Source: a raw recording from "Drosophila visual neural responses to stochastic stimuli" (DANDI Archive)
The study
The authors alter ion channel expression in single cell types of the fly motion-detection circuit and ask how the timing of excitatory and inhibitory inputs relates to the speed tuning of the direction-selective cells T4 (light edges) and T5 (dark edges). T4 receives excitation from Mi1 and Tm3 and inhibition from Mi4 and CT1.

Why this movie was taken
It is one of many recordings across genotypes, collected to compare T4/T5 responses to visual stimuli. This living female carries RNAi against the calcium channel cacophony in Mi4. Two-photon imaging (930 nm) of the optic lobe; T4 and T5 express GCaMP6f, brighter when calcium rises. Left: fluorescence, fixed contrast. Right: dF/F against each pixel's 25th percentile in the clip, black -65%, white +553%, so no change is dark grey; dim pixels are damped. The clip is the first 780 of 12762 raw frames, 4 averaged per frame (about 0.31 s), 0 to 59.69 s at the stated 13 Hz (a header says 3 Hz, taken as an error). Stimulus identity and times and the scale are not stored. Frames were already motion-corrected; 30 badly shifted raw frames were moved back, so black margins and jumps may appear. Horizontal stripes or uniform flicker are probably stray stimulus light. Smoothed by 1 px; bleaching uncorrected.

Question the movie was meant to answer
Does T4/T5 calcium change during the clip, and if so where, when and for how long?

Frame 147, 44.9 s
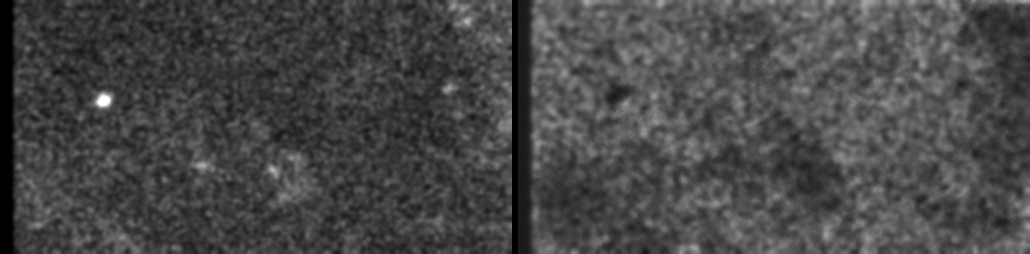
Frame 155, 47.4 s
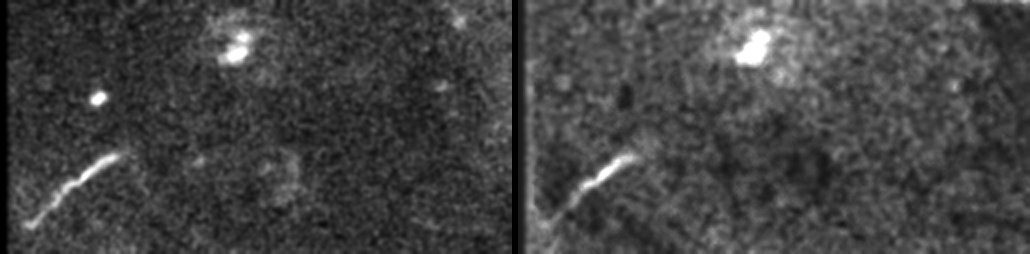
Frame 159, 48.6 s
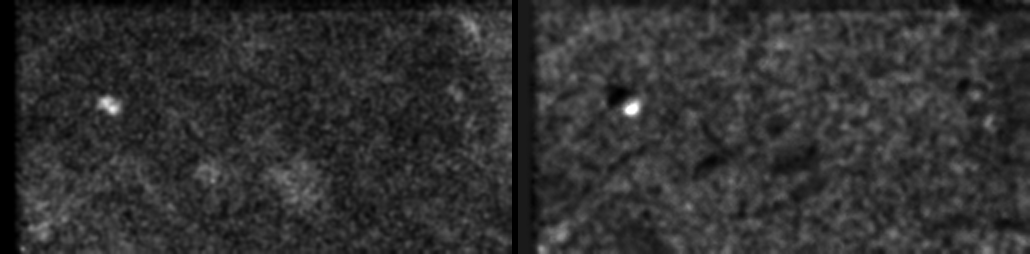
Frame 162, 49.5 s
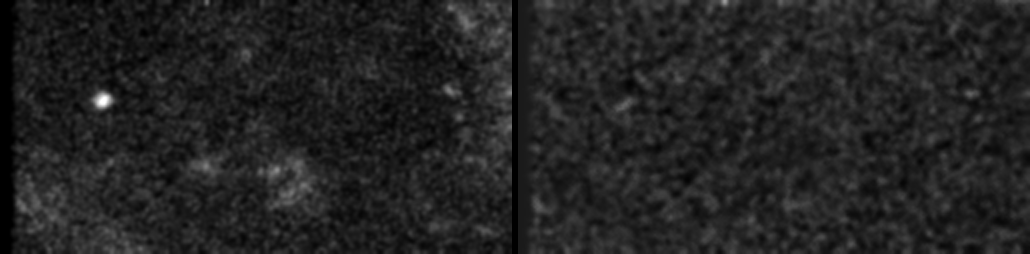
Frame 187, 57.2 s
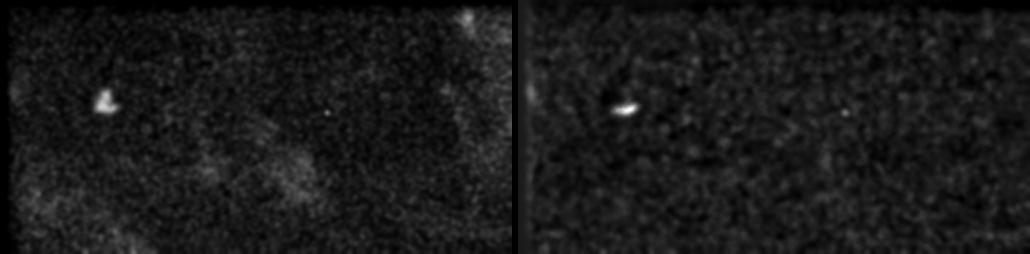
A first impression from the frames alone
Calcium may progress along the neurite over seconds, including a late second arm. The notes report that the neurite brightens first mainly in one half (46.2 s) and fully by 47.4 s. At 47.7 s I also see a fainter line leaving its bright end at an angle, toward the neuropil below. At 49.2 s weak dF/F seems to lie along that same line, although the notes call this moment quiet. Electrical spread along a neurite takes milliseconds, so an advance over 1 to 3 s would not be conduction in one axon. More likely readings are a bundle of T5/T4 axons from neighbouring columns recruited in turn by an edge, or slower calcium handling in one stretch. The second arm is near the noise, so confidence is moderate for the two halves and low for the arm.

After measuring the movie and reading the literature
Neighbouring motion-neuron fibres light at different times
A bent fibre in the fly's motion-vision centre seemed to light up bit by bit, but two recordings of the same spot suggest it is probably several neighbouring nerve fibres active at different moments rather than calcium creeping along one fibre, although one slow bent fibre is not ruled out.

What could not be tested comes first: raw 13 Hz frames, a z-stack, later stimulus cycles and the stimulus itself were unavailable. Timing below one 0.31 s frame is interpolated, and the cause is inferred. Everything rests on one field in two recordings, probably one fly (identical anatomy; listed under different subject ids).

T4 and T5 are small columnar motion detectors with neighbouring processes and several direction preferences (reviewed in PMC7069908). The reader saw a neurite brighten in stages and a faint second limb follow, and proposed a bundle or slow calcium.

The straight limb has a strong event at 46-48 s in 2 of 2 recordings. Calcium does not take 1-3 s to cross it in either. Its lower-left half lags by 0.25-0.45 s in the main clip, depending on whether motion-jump frames are kept, and by 0.15 s in rec_15982620. A short lag with the same sign is seen twice, but four-frame averaging, shifts of up to 9 px and an overlapping line could produce it.

The second limb is sound as an observation. It exceeds 6 of 6 parallel control lines, and none of 158 windows outside the events reaches its level at frames 72-76. Averaging and projection would not invent a line there, but they do affect its timing: its lag falls from 0.30 and 0.75 s to 0.10 and 0.35 s without the jump frames.

Is it the same cell? In 2 of 2 recordings the limb lights at 22-23 s while the straight limb is silent. In rec_15982620 it resolves into two strands about 12 px apart with different time courses. Both favour more than one cell, about 60%. Evidence against this also exists. The main clip's late line appears to lie on the strand that stays near baseline at that time in rec_15982620, so it repeats on the same strand in only 1 of 2. The other strand is active around or after both straight-limb events there, as a true continuation would be, though its baseline is noisy. One bent neuron with a slower limb therefore keeps about 25%, and a mixture is possible. A focus difference between recordings could also decide which strand is visible.

Nothing ties this to the Mi4 knockdown: no other field showed these neurites. The source paper could not be opened, and its abstract is silent. Individually responding T4/T5 processes are known (PMC8769539). What remains is a modest example and a caution: adjoining fibres can imitate a travelling signal.

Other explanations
1. One bent neuron with weaker, slower calcium in its second limb: about 25%. For: the limb meets arm 1's end; the arm outlasts arm 1 in the main clip; strand B follows arm 1 in rec_15982620. Against: strand A fires without arm 1 in 2 of 2 recordings and stays near baseline during arm 1's event in rec_15982620. A mixture (B belongs to arm 1, A to another cell) fits too and is not excluded.
2. Focus or lateral motion, or registration error. About 50% for the size of the lags: they change from 0.25 to 0.45 s (arm 1 lower-left) and from 0.75 to 0.35 s (outer second arm) when jump frames are removed, and frames 159-160 moved by 7-9 px. About 5% for the second arm's existence: 6 of 6 control lines stay flat. Focus change as the reason that strand A lights in one recording and B in the other is untested and possible, because the best shift between the recordings differs by up to 9 px between structures (spot, neurites, patches).
3. Noise or stray light: below 3% for the arm (0 of 158 windows).
4. A calcium wave taking 1-3 s along arm 1: below 3% (0 of 2 recordings; lags 0.15-0.45 s).

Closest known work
Nearest paper opened: PMC8769539 (passages). GCaMP6f in T4/T5 axon terminals during moving ON and OFF edges, with single units extracted and mapped by tuning and receptive-field position. Same: neighbouring T4/T5 processes respond individually. Differs: terminals with known stimuli; no timing along neurites in the passages read. What is left as new: only this example of two adjoining neurites with different response times, in one field.
PMC5047565 (passages): maps of T4/T5 terminal responses to motion direction; regional, not single neurites.
PMC7069908 (passages): review of T4/T5 direction coding and subtypes; supports neighbours with different preferences.
PMC6664352 (abstract only): calcium transients differ between soma, axon and dendrite; relevant to the single-cell rival.

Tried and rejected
Parallel-line control in a check returned NaN; redone in a check. Correlation of arm 2 between recordings using the main clip's trace was 0.03: it counts against a clean repeat, but the trace lay about 5 px off and partly outside the field, so rec_15982620 was traced separately. The 157-159 line averages only 38 and 29 in its first frames on that trace (SD 18), because it lies on strand B; the strand-specific measure gives a three-frame z of 6.3. My earlier statement that rec_15982620 shows no lower-left lag was wrong: it is 0.15 s. Lower-left amplitude was not used as evidence because depth and an overlapping line confound it. Searches for slow calcium spread in T4/T5 neurites returned no such report.

